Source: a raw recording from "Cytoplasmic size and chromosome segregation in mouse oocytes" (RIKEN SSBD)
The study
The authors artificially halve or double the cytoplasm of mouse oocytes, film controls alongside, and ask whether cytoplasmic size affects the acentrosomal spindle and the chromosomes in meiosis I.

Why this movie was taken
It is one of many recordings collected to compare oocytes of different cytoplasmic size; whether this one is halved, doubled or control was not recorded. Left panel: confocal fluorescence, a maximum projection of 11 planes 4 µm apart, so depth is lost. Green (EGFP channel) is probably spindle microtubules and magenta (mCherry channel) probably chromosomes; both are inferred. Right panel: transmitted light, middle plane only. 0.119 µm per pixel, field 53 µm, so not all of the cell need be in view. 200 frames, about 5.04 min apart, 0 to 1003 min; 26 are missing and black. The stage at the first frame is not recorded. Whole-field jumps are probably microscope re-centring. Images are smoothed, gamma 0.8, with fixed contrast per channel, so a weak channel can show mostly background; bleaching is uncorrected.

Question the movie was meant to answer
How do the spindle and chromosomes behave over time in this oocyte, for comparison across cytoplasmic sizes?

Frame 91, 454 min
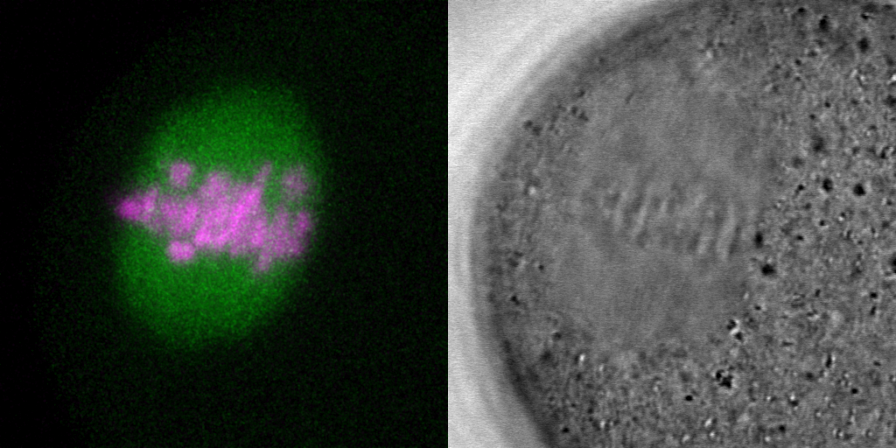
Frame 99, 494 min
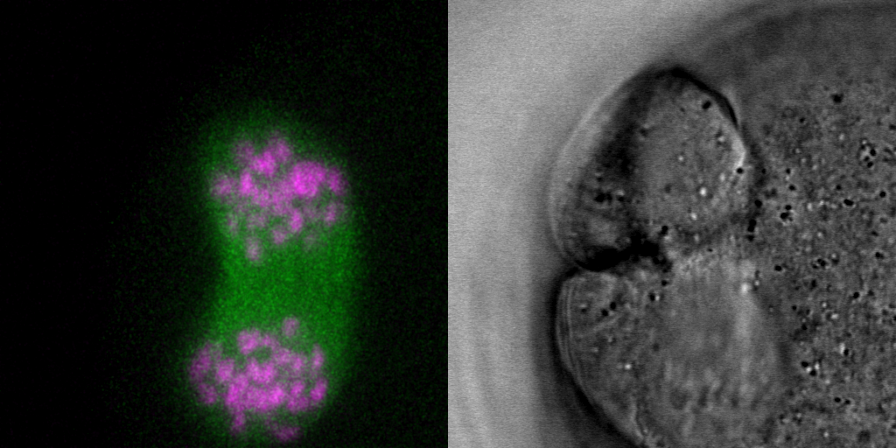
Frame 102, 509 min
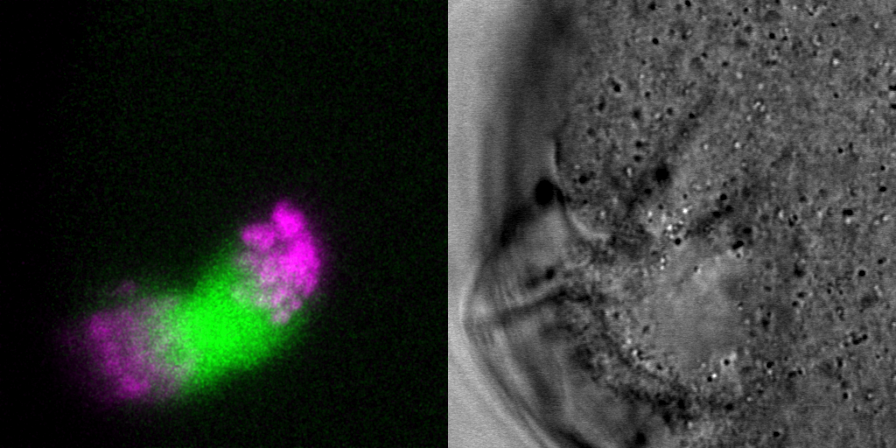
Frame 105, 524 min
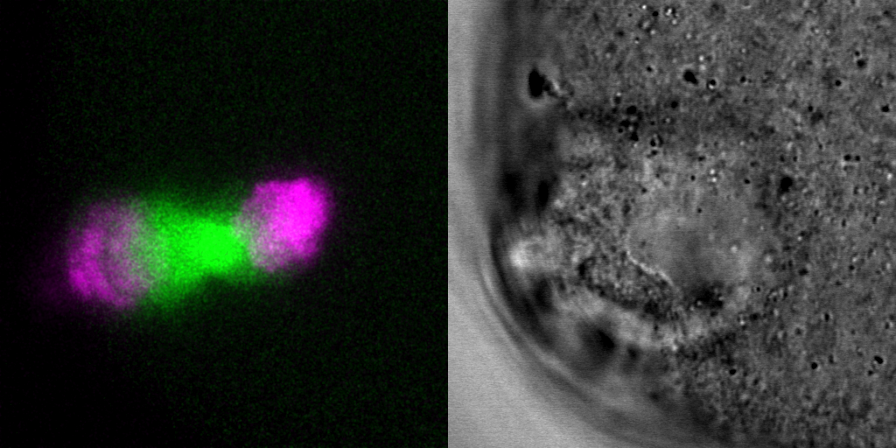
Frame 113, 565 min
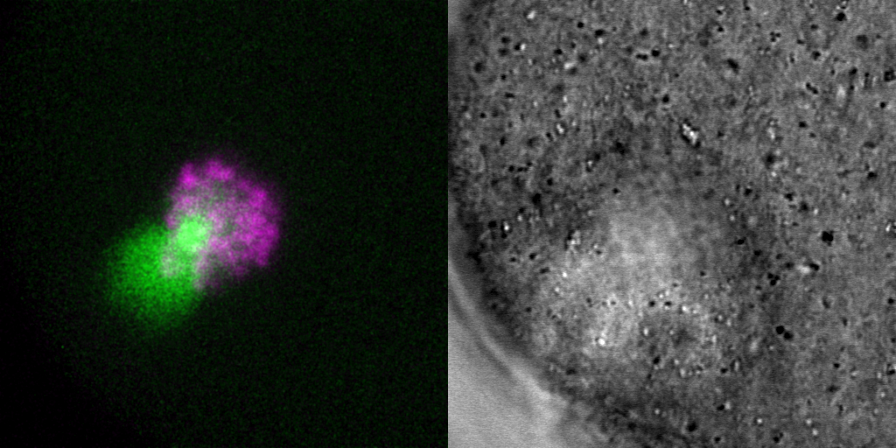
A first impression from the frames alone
Two competing polar-body bulges form, and the one that looks more rounded at first is apparently abandoned. Seen: the cortex is smooth at 489 min. By 494 min a deep furrow separates two bulges, each holding a chromosome set. One bulge is outlined almost all round, so it looks nearly pinched off. By 509 min a single protrusion remains over the other set, and the set from the well-outlined bulge appears to have swung into the cytoplasm. Established: in mouse meiosis II, an ingressing furrow and cortical attraction rotate a parallel spindle so that one set wins (PMC8448345). Inference: the winner may be decided by something other than early bulge size, such as membrane tension or small differences in distance, and an advanced protrusion can be resorbed within about 15 min. The other bulge is partly cut by the field, so their sizes cannot be fairly compared.

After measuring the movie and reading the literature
Egg starts two buds, keeps one
When this mouse egg divided with its spindle lying along its surface, two buds rose, one over each chromosome set; the spindle then swung round, one bud flattened and the other became the polar body, a sequence already described for the egg's second division.

Two tests the stronger claim needs come first. Three-dimensional tracking could not be run, because only projections are available. Bulge height over each set was run and, in this movie, shows no stable lead for the bulge that lost.

The observation itself holds. At 489 min anaphase has begun with the spindle lying along a smooth cortex. Five minutes later a deep furrow on the near side separates two bulges, one over each chromosome set. By 509 min one protrusion remains. The spindle turns one way, 0 to 78 degrees between frames 98 and 105. The set under the well-outlined bulge moves from about 17 to 29 um from the cell edge while the other goes from about 21 to 8 um. Frame 101 is missing, but the turning, the spindle's bend and the furrow notch agree on identity, and the expelled set later sits outside the cell. The losing bulge was not nearly pinched off: the spindle runs unbroken past a one-sided furrow.

Two bulges with rotation occur in 3 of 3 oocytes that divided, two of them with one nucleus. The fourth movie shows no anaphase and no bulges in the frames sampled. The losing bulge flattens clearly in two; in L1 the lobes appear to run together.

This is mostly known biology. In meiosis II, two protrusions rise, the cortex furrows between them, the spindle rotates and one protrusion collapses (PMC8448345). In meiosis I, spindles not perpendicular to the cortex furrow early on the near side (PMC6168559). What is left as new is seeing the two-bulge sequence in meiosis I.

The first reader's inference is partly supported. In L1 the cortex over the set that later stayed stood about 3 to 4 um above the resting outline in frames 115-116, against about zero over the other, at three thresholds. In L19 the same held in one frame only, about 1.5 um against -0.7, and reversed within 20 min. The outline varied by about 0.4 to 1.3 um before anaphase. So early height did not fix the outcome in two oocytes. In L1 and the main movie the set that stayed was at first the nearer one, against the meiosis II tendency; L19 is mixed.

Could the imaging make this? The transmitted image is one plane, so in the main movie the better outline may be focus. The green outline is a projection, which hides bulges facing the lens and could misrank them.

The cause is untested: no actin, myosin or membrane label. The source paper's full text was not available; its abstract does not touch on this. I rate it a new case of a known kind, with a small lead.

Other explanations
1) The upper bulge looks more advanced only because it lies in the transmitted-light plane: about 55% in the main movie, where the projected outline gives no stable lead. Less likely in L1 and L19, where the projected outline shows it, although projection flattens bulges pointing towards or away from the lens and could still misrank them. 2) Sets misidentified across frame 101: about 4%, given the tilt series and notch. 3) Whole-cell rolling: about 4% in the main movie, as set-to-edge distances change in opposite directions; some cell turning is seen in L1 frames 120-122. 4) Membrane damage or blebbing from manipulation: about 3%, as bulges appear over both sets only after anaphase onset and a polar body follows. 5) A peculiarity of the two-nucleus oocyte: about 3%, as L1 and L19 start with one nucleus. 6) The set nearer the cortex is expelled, as tends to happen in meiosis II: did not hold at first in the main movie or L1, mixed in L19; flat distances only.

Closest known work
Nearest: PMC8448345 (opened in part): meiosis II; two protrusions above the two chromatid sets, one-sided ingression, rotation, collapse of the protrusion over the set that goes in. Same sequence; differs in division (II, not I). It reports the expelled set tending to be nearer the cortex beforehand (76.4% of its experimental distribution) and, in the passages read, does not ask whether early bulge height predicts the winner. PMC6168559 (opened in part): meiosis I; cortical non-perpendicular spindles furrow early and only on the near side (n = 11), and if one pole anchors the division is asymmetric (n = 13); the passages read do not describe two bulges competing in meiosis I. PMC3179692 (opened in part): meiosis II cap protrusion plus one-sided furrow rotates the spindle. PMC7341875 (opened in part): meiosis I protrusion and furrow timing; less close. Left as new: the two-bulge sequence seen in three meiosis I oocytes, and the unproven early lead of the loser in two.

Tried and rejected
Went against the early-lead reading: the main movie gives no stable lead at frame 99 (median retained/expelled 0.1/1.3, 0.3/0.6, 1.7/-0.3 um) or frame 100 (0.1/0.4, 0.1/0.3, 0.9/0.5); in L19 the lead is one frame long (95: 1.5/-0.7, 1.5/-0.7, 1.8/-0.4) and at 97 upper heights are about level; in L1 at frame 114 the 95th percentiles are level at the lowest threshold (3.8/3.9), and at 117 the expelled side reaches 4.1 against 4.7 to 5.4 at two thresholds. The nearer-set test is mixed in L19, retained/expelled 12.1/11.0 um (94), 13.1/11.9 (95), 8.1/9.9 (97), 7.6/7.1 (98). The retained set was nearer at first in L1, 6.1/9.5 um (112), 7.1/9.8 (114), and in the main movie, but edges there include the bulges after onset. Method failures: splitting the plate before anaphase divided it left to right, so frames 95-97 of a check were discarded; circle fits in a check were poor at main frames 102 and 105. My first draft said 3 of 3 for the early lead; the check in a check cut it to 2. A search for fused or doubled oocytes with this behaviour found nothing relevant.

